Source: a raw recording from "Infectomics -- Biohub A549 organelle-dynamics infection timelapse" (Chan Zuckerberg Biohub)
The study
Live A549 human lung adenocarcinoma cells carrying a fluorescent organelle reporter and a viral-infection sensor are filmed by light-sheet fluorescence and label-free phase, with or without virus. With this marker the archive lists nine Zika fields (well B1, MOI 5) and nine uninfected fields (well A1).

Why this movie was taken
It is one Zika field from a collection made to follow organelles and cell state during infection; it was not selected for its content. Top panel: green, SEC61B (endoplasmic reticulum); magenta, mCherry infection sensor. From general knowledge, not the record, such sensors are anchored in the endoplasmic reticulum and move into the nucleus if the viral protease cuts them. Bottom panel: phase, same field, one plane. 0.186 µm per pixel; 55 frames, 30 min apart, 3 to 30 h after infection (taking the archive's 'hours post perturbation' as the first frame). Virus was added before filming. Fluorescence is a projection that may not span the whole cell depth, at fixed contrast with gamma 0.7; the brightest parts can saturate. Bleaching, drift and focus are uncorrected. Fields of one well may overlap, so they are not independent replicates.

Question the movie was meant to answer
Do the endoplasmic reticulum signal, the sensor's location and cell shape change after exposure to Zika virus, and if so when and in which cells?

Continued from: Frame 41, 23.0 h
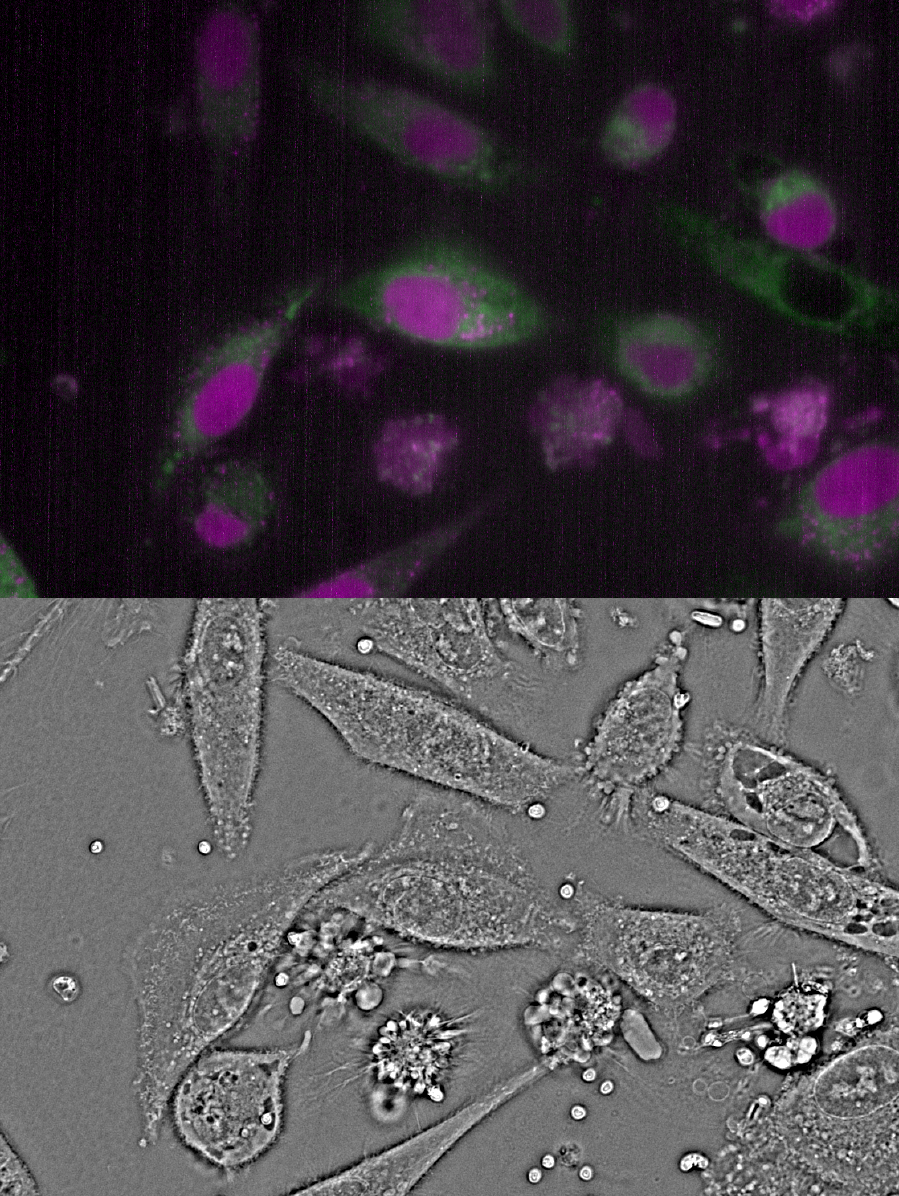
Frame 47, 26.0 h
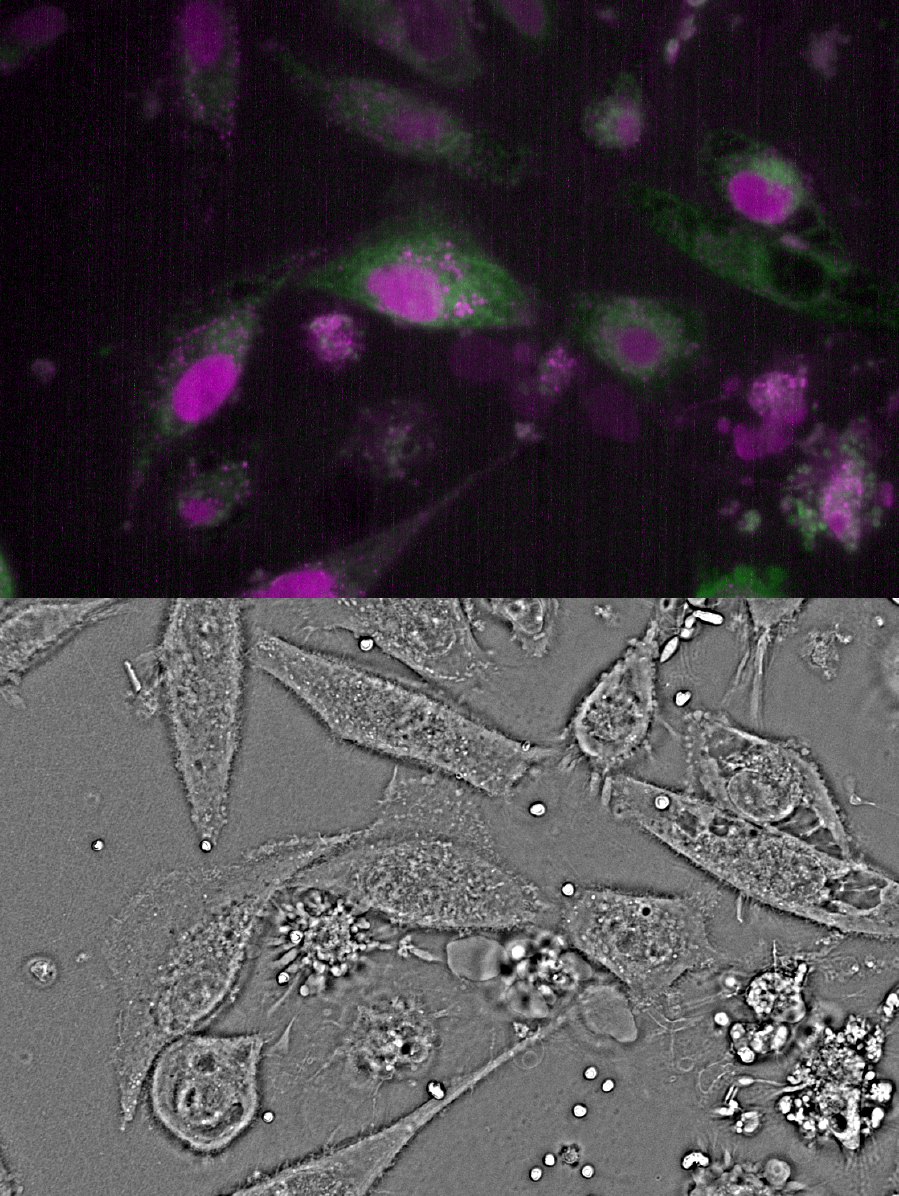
The right-hand pair's surviving sister now dies as its partner did. It is flat until 24 h. By 24.5 h it has contracted, with SEC61B broken into blebs around a still compact mCherry-rich nucleus; by 25 h mCherry is scattered through the corpse, as apoptotic nuclear breakdown would do. This adds a death to those preceded by nuclear sensor, but sisters share a history, and similarly shifted cells, including the triangular one, survive. Zika-triggered apoptosis is plausible, not proven. At the bottom edge a SEC61B-rich, sensor-poor cell also collapses into grape-like blebs between 25.5 and 26 h.

Older corpses are failing. The oval cell loses most mCherry around 24.5 h while a pale bleb swells beside it, suggesting membrane rupture and leakage; the former spindle cell inflates large, faintly mCherry-filled blebs. Both fit secondary necrosis.

The infection candidate keeps its ER cap and bright nucleus, but its large cavities give way to smaller ones between SEC61B strands. The SEC61B-richest cell's vacuoles enlarge into a cavity at one end; its near-absent sensor leaves its infection state unknown.

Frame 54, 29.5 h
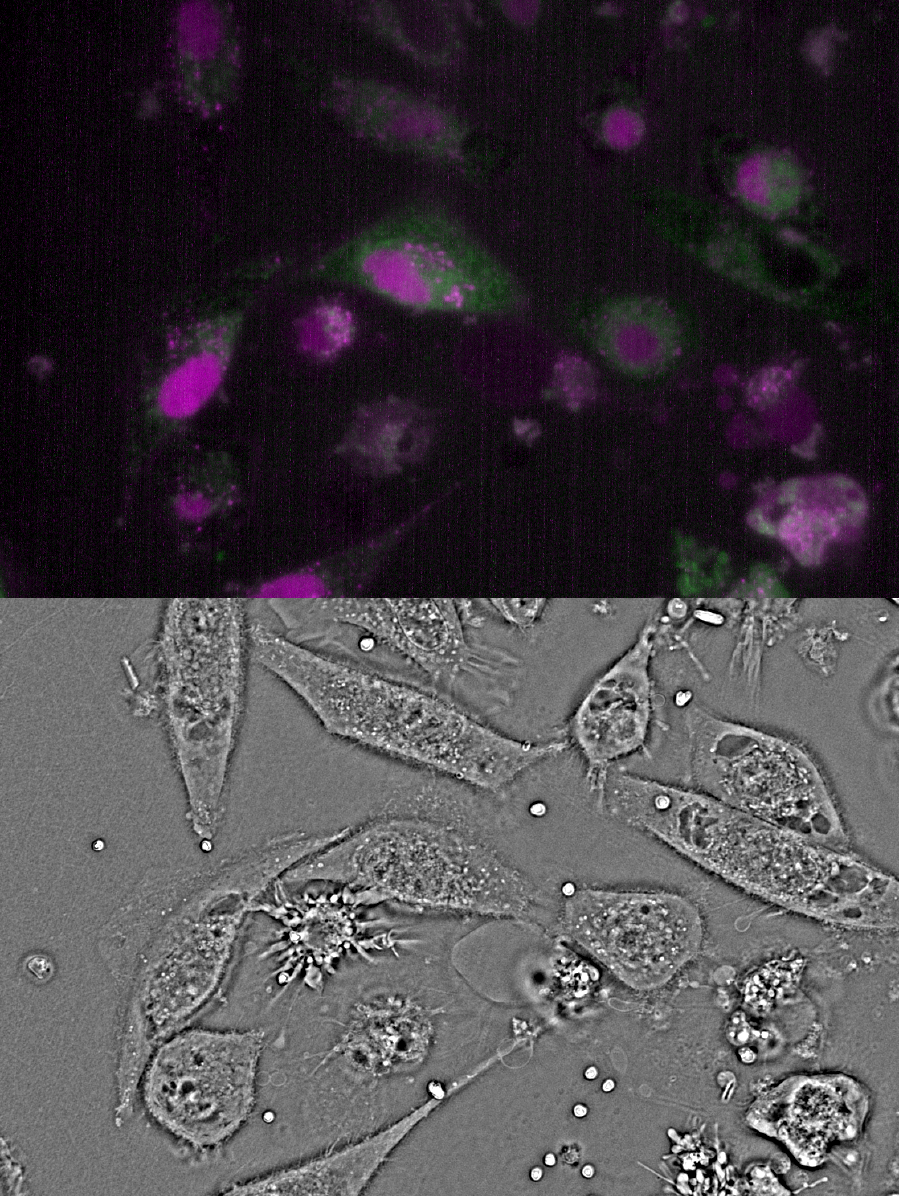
The infection candidate now looks more like a Zika-remodelled cell. By 28 h its perinuclear ER has gathered into a rounded mass that presses the nucleus into a half-moon, and it stays that way as cavities enlarge at both ends of the cell. In other work, Zika concentrates ER into perinuclear replication compartments (PMC10754076), and in most infected A549 cells these lie on one side of the nucleus (PMC13288479). Nuclear mCherry still exceeds the cytoplasm, though it dims by about a third after 27 h. Without viral staining a stress-induced ER whorl remains possible.

The teardrop cell nearby, its sister, follows: by 28.5 h its SEC61B cap thins and mCherry stands out as a compact, nucleus-sized body beside cavities in phase. Vacuoles also appear from 27 h in the mCherry-bright cell left of the triangular one, and cavities persist in the lower-left cell. Vacuolation thus accompanies sensor release in several cells; the SEC61B-richest cell keeps its large cavities but has too little sensor to judge.

The cell that collapsed at the bottom edge stays a cluster of blebs. The former spindle cell's bleb balloons as its mCherry fades, consistent with water entry and dilution or leakage. The surviving sister's fragmented corpse merges into one ragged body by 28-29 h, with SEC61B and mCherry mixed, probably through swelling and bleb fusion.

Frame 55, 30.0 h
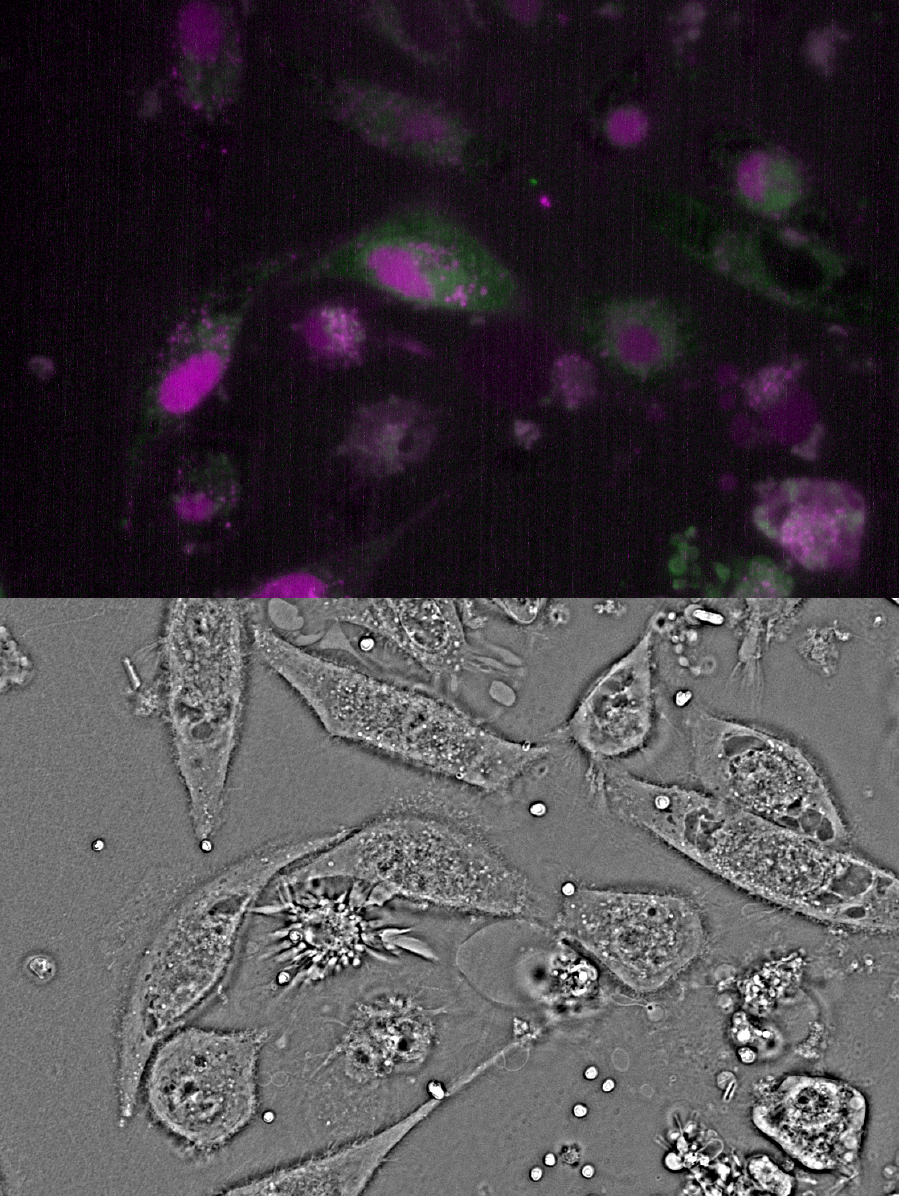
The end of the movie brings no new collapse; the dying cells keep swelling and shedding membrane. The spiky, blebbed cell below the triangular cell inflates several of its thin processes into smooth, leaf-shaped bulges, one faintly mCherry-filled, within half an hour. Fluid entering poorly supported membrane would do this. Similar pale swellings appear beside the top-edge cell, whose viability is unclear. At the bottom edge, the blebs of the already collapsed SEC61B-rich cell loosen further, fitting vesiculation of ER-bearing remnants.

The infection candidate keeps its ER mass, indented mCherry-rich nucleus and cavities. The teardrop cell keeps its compact mCherry signal but narrows, with its cavities less distinct, perhaps through contraction or focus. The triangular cell and its left neighbour remain spread although their nuclei hold about five to eight times their cytoplasmic mCherry, so sensor release does not mean imminent death.

Over 27 h the sensor moved gradually into most nuclei, then ER remodelling, vacuolation and death emerged late and unevenly. Three fields of the uninfected well showed none of this in the frames examined: nuclei stayed dimmer than the cytoplasm and cells kept dividing without cavities or grape-like corpses. Zika therefore most plausibly drives the change, though one control well and no viral staining leave single cells unassigned.

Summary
Zika relies on the ER to make and cleave its polyprotein and to build replication sites, so protease activity, ER remodelling and cell fate should be linked. At 3-8 h these A549 cells migrate, deform their nuclei and rearrange sensor puncta, and early vacuoles come and go. Two cells round and divide at 9-11 h. Nuclear mCherry rises steadily: in the triangular cell the nuclear-to-cytoplasmic ratio goes from about 0.6 at 3 h to parity near 9 h, 2 at 16 h and 5 at 30 h, and other cells follow. The spindle cell collapses at 11.5 h, two more cells by 18 h, and others at 22.5-23, 24.5 and 26 h, probably by apoptosis followed by swelling. Two sisters carry one-sided ER from about 12 h; in the infection candidate, cavities open from 17 h and the ER mass presses the nucleus into a half-moon by 28 h. Vacuoles enlarge in several cells from 22.5 h.

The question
The movie answers largely, with the uninfected fields. Sensor location changes clearly, from about 9-12 h in the triangular, left, oval and lower-left cells and later in others. Measured uninfected nuclei stay at about 0.3-0.8 of their cytoplasm to 30 h, although their cytoplasmic sensor persists or increases. Sensor build-up, time and illumination alone therefore do not explain the shift, and viral protease release is the likeliest cause. ER organisation changes most in the candidate and its sister (16-30 h). SEC61B falls about fivefold across this field but only about twofold in an uninfected field; another Zika field also falls only about twofold, so its level is a poor marker alone. Shape changes include mitotic rounding (9-10.5 h), blebbed death (11.5 h onward) and late vacuolation; three uninfected fields show divisions but no such corpses or cavities in the frames examined. Responses are not synchronised: the triangular cell stays spread at 30 h. One control well and no viral staining limit certainty for single cells.

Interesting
1. The infection candidate and teardrop cell are sisters from the 10-11 h division, and both build a one-sided ER mass that displaces the nucleus. Zika replication vesicles cluster this way in most infected A549 cells by 24 h (PMC13288479). Inherited infection is plausible; mitotic leakage is not needed to explain their bright nuclei, since undivided cells shift too. Confidence is high for lineage, moderate for cause. Test with viral RNA and NS3 staining.

2. One SEC61B-poor cell expresses sensor but keeps an uninfected-like ratio of about 0.7-0.9, yet dies at 22.5-23 h. It may be an uninfected bystander or a cell killed before detectable cleavage. The SEC61B-richest cell cannot inform this: it vacuolates from 22.5 h but has almost no sensor even at 3 h. Confidence is fairly high for the ratios, low for cause. Test by staining NS3 or double-stranded RNA in both, plus ER-lumen and endosome markers to identify the cavities.

3. Corpses swell hours after collapse, and the former spindle cell carries a huge pale bleb at 30 h. This suggests secondary necrosis without visible clearance, perhaps releasing virus or inflammatory contents. Confidence is moderate for swelling, low for release. Test with caspase and membrane-permeability dyes, caspase inhibition and virus titration.

